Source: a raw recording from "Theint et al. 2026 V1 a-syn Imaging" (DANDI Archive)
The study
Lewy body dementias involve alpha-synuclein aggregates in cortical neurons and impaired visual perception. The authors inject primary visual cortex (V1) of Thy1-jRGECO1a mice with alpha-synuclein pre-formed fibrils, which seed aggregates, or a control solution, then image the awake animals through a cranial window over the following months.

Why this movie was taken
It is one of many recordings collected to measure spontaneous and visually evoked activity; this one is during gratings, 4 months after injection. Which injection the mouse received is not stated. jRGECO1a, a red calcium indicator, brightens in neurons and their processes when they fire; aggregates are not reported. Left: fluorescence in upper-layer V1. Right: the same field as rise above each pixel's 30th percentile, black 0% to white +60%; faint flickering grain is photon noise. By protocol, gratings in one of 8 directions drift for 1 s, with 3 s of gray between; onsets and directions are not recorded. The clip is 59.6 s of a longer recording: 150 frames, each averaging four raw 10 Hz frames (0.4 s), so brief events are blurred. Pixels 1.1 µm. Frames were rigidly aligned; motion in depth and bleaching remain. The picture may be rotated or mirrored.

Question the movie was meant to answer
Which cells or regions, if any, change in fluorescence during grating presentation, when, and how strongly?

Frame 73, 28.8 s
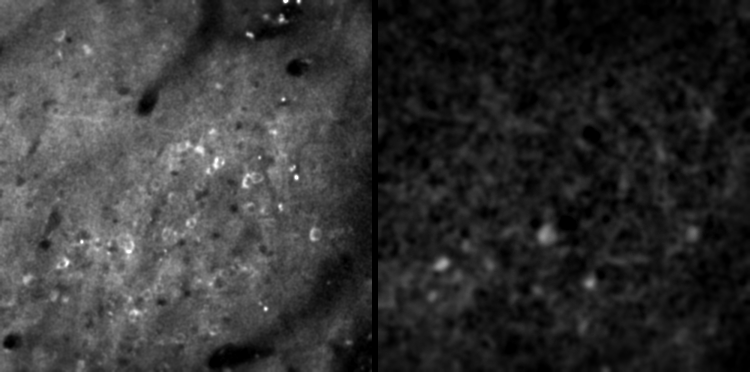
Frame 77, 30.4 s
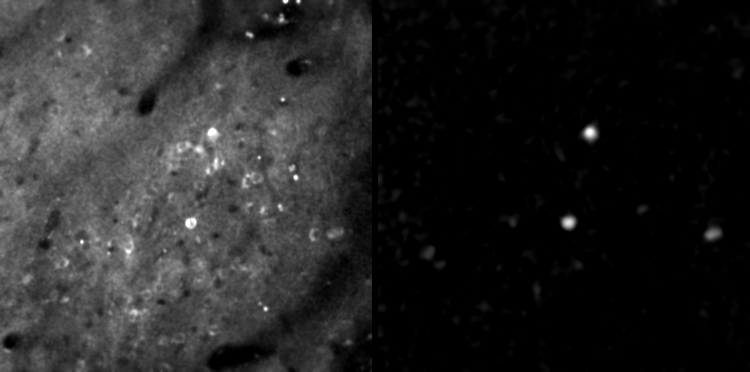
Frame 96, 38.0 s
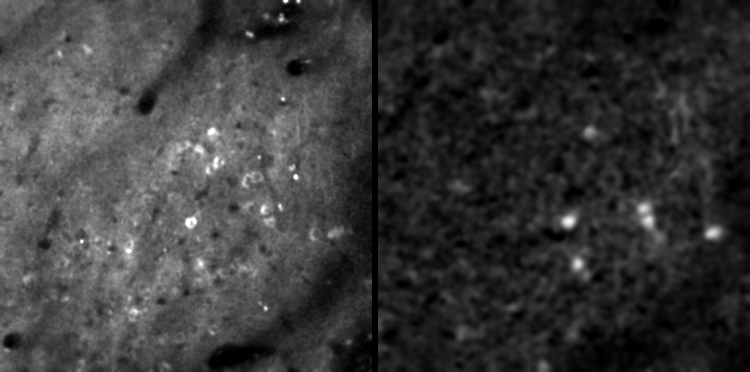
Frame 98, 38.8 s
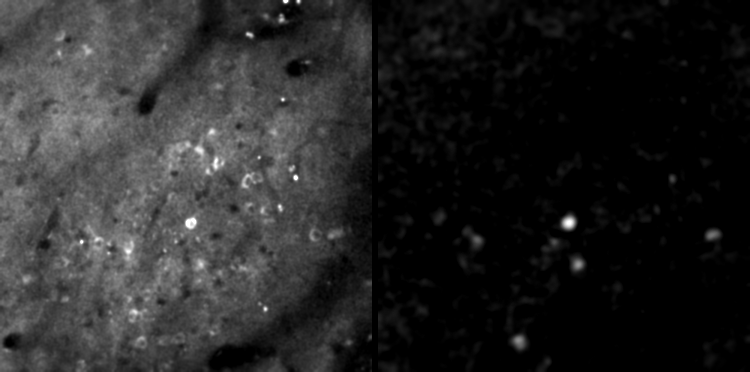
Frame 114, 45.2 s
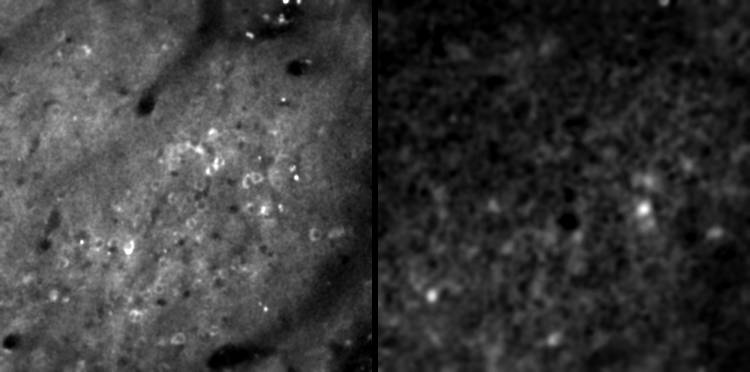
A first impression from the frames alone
Overlapping sets of somata stand out when neuropil is at its lowest. At 27.2, 35.6 and 44.0 s about eight to twelve somata are moderately raised while the neuropil is almost black. The sets appear to overlap: at least four positions seem shared between 27.2 and 44.0 s, and about three or four between 27.2 and 35.6 s. The times are roughly 8.4 s apart, late in the cycle or at its turn. This could be a group preferring the low-neuropil phase, for instance cells suppressed by gratings, firing at their offset, or released when shared inhibition falls. Residual indicator or reduced neuropil contamination could also make the same bright rings stand out.

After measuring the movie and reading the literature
Same cells brighten just before network lows
In one recording of mouse visual cortex, about ten cells that stood out when the background glow dipped were also slightly raised 0.4 s before most other dips, but not at the bottom of the dip, and the other recordings did not clearly repeat it.

Tests that came out against the finding, or could not be run, come first. The cells do not brighten at the neuropil minimum: 0 of 90 are raised in raw signal at the 15 lowest frames, 46 at the highest, and 0 of 85 in each of six movies, though weak rises would be missed. The pattern does not clearly repeat in 0 of 5 other movies, including the same mouse with gratings; one is borderline. Grating onset and direction are not recorded, so cause cannot be tested.

What is seen: 13, 9 and 15 somata stand out at 27.2, 35.6 and 44.0 s, with real raw rises of 11-50% in all but one. Their isolation is produced by the display, which turns everything below each pixel's 30th percentile black; 83-98% of the panel is black there, against a median of 26%, and fewer blobs than usual are visible. Two of the three frames precede the minimum by one frame, and most lit cells fade when it arrives. Overlap among these three frames alone is 12 against 7.7 expected, P = 0.06, and depends on threshold.

Held-out troughs changed my first reading. One frame (0.4 s) before 11 other troughs, the ten shared cells average 6.4% raw above their median. Random cells give 0.8%, activity-matched cells 0.7%, and none of 149 time shifts reaches it; 9 of 11 troughs and 9 of 10 cells agree. At the trough the value is -0.1%. Thus, in this clip, a set does recur, as neuropil falls rather than at its lowest. Other frames at similar cycle phase give 0.7%, so a fixed phase is not enough, but the cycle fits 10.1 frames better than 10, and the trough may simply mark the cycle better.

Five of 85 ROIs peak late in a fixed 4-s cycle; three of them are among the six cells shared by 27.2 and 44.0 s. At a 10.1-frame period only two remain, and one passes both split halves. Subtracted traces of two cells are anticorrelated with neuropil (-0.33, -0.24), their raw traces are not.

Averaging four raw frames limits timing to 0.4 s, and the clip is 600 of 1500 raw frames. Rigid alignment is not the source: residual shifts are at most 0.4 px and background structure is unchanged; small depth motion remains possible.

A delayed or offset grating response is the likeliest cause, inferred only. Delayed grating activity in awake mouse V1 is published (PMC4537103), as is coherent grating-driven neuropil (PMC5519560). The source paper could not be opened. Left as new is one clip's recurring pre-trough set; stimulus times and the full recording would decide it.

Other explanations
1. Only asynchronous events plus black display, no recurring set: about 30%. For: low overlap of 90 & 111, raw counts below median at all three frames, no clear repeat. Against: held-out troughs.
2. Cells released by falling inhibition or suppressed by gratings, driven by low neuropil: about 5%. For: after neuropil subtraction ROIs 30 and 31 correlate -0.33 and -0.24 with neuropil, and 6 of 6 and 5 of 6 of their largest events are at low neuropil (rank <=0.32); full subtraction gives 7 of 85 anticorrelated and 5 of 85 raised at minima, p<.01; at the trough the set falls less than other cells (-0.1 vs -4.3%, random-cell P<0.001). Against: raw correlations of both are positive (0.10, 0.08); no absolute raw rise at troughs.
3. Cycle phase alone: against, other frames at phases 6-8 give only 0.7% (28 frames). But the best period is 10.1 frames, so the trough may mark the cycle better than a fixed fold.
4. Neuropil over-subtraction: creates anticorrelation (r<0 in 1, 12, 33 of 85 at factor 0, 0.7, 1), but the pre-trough rise is in raw signal.
5. Motion: lateral shift <=0.4 px; structure away from cells unchanged (0.900-0.906, median 0.901). Depth motion not fully excluded.
6. Light leak: unlikely, dip scales with brightness.

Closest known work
Nearest: PMC4537103 (opened, passages): grating flashes in awake mouse V1 evoke early and long-delayed (about 2 s) activity, by patch clamp and calcium imaging. Same: late activity after gratings. Differs: flashes; reactivation preferentially of early-activated cells. Left as new: a partly separate set timed to the neuropil fall, in one clip.
PMC5519560 (opened, passages): grating-driven neuropil in mouse V1 is strong, reliable, coherent over at least 200 um and contaminates somata (scale about 0.6). Same background; the passages do not ask which cells rise before troughs.
PMC6098074 (opened): calretinin-cell surround suppression. PMC8643497 (opened): cortical alpha-synuclein imaging; no such result in passages read. PMC5823956 (abstract only): neuropil decontamination.

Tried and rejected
My first version said the set did nothing special at other troughs. That tested the trough itself; a check already showed 6.4% one frame earlier against a shift 95th percentile of 4.3, and checks confirm it. I withdraw that, and the claim that the cells follow only phase. Independent circular shifts as overlap null predicted more raw overlap than seen (6.8, 5.0, 6.6), so a size-and-rate null was used. Other results against a purely ordinary reading: fully subtracted counts at 69, 90, 111 are at the 82nd, 65th, 82nd percentile; population-vector similarity of 69 & 111 is at the 96th, of 70 & 91 at the 99.8th. Trough-to-trough similarity vanishes after removing each cell's neuropil loading (0.102 to -0.026). At lag 0, cross-validated sets exceed other cells in three other movies (raw P 0.02, <0.01, 0.034), but absolute signal is negative: these cells fall less. 'R^2' in a check is the unexplained fraction.

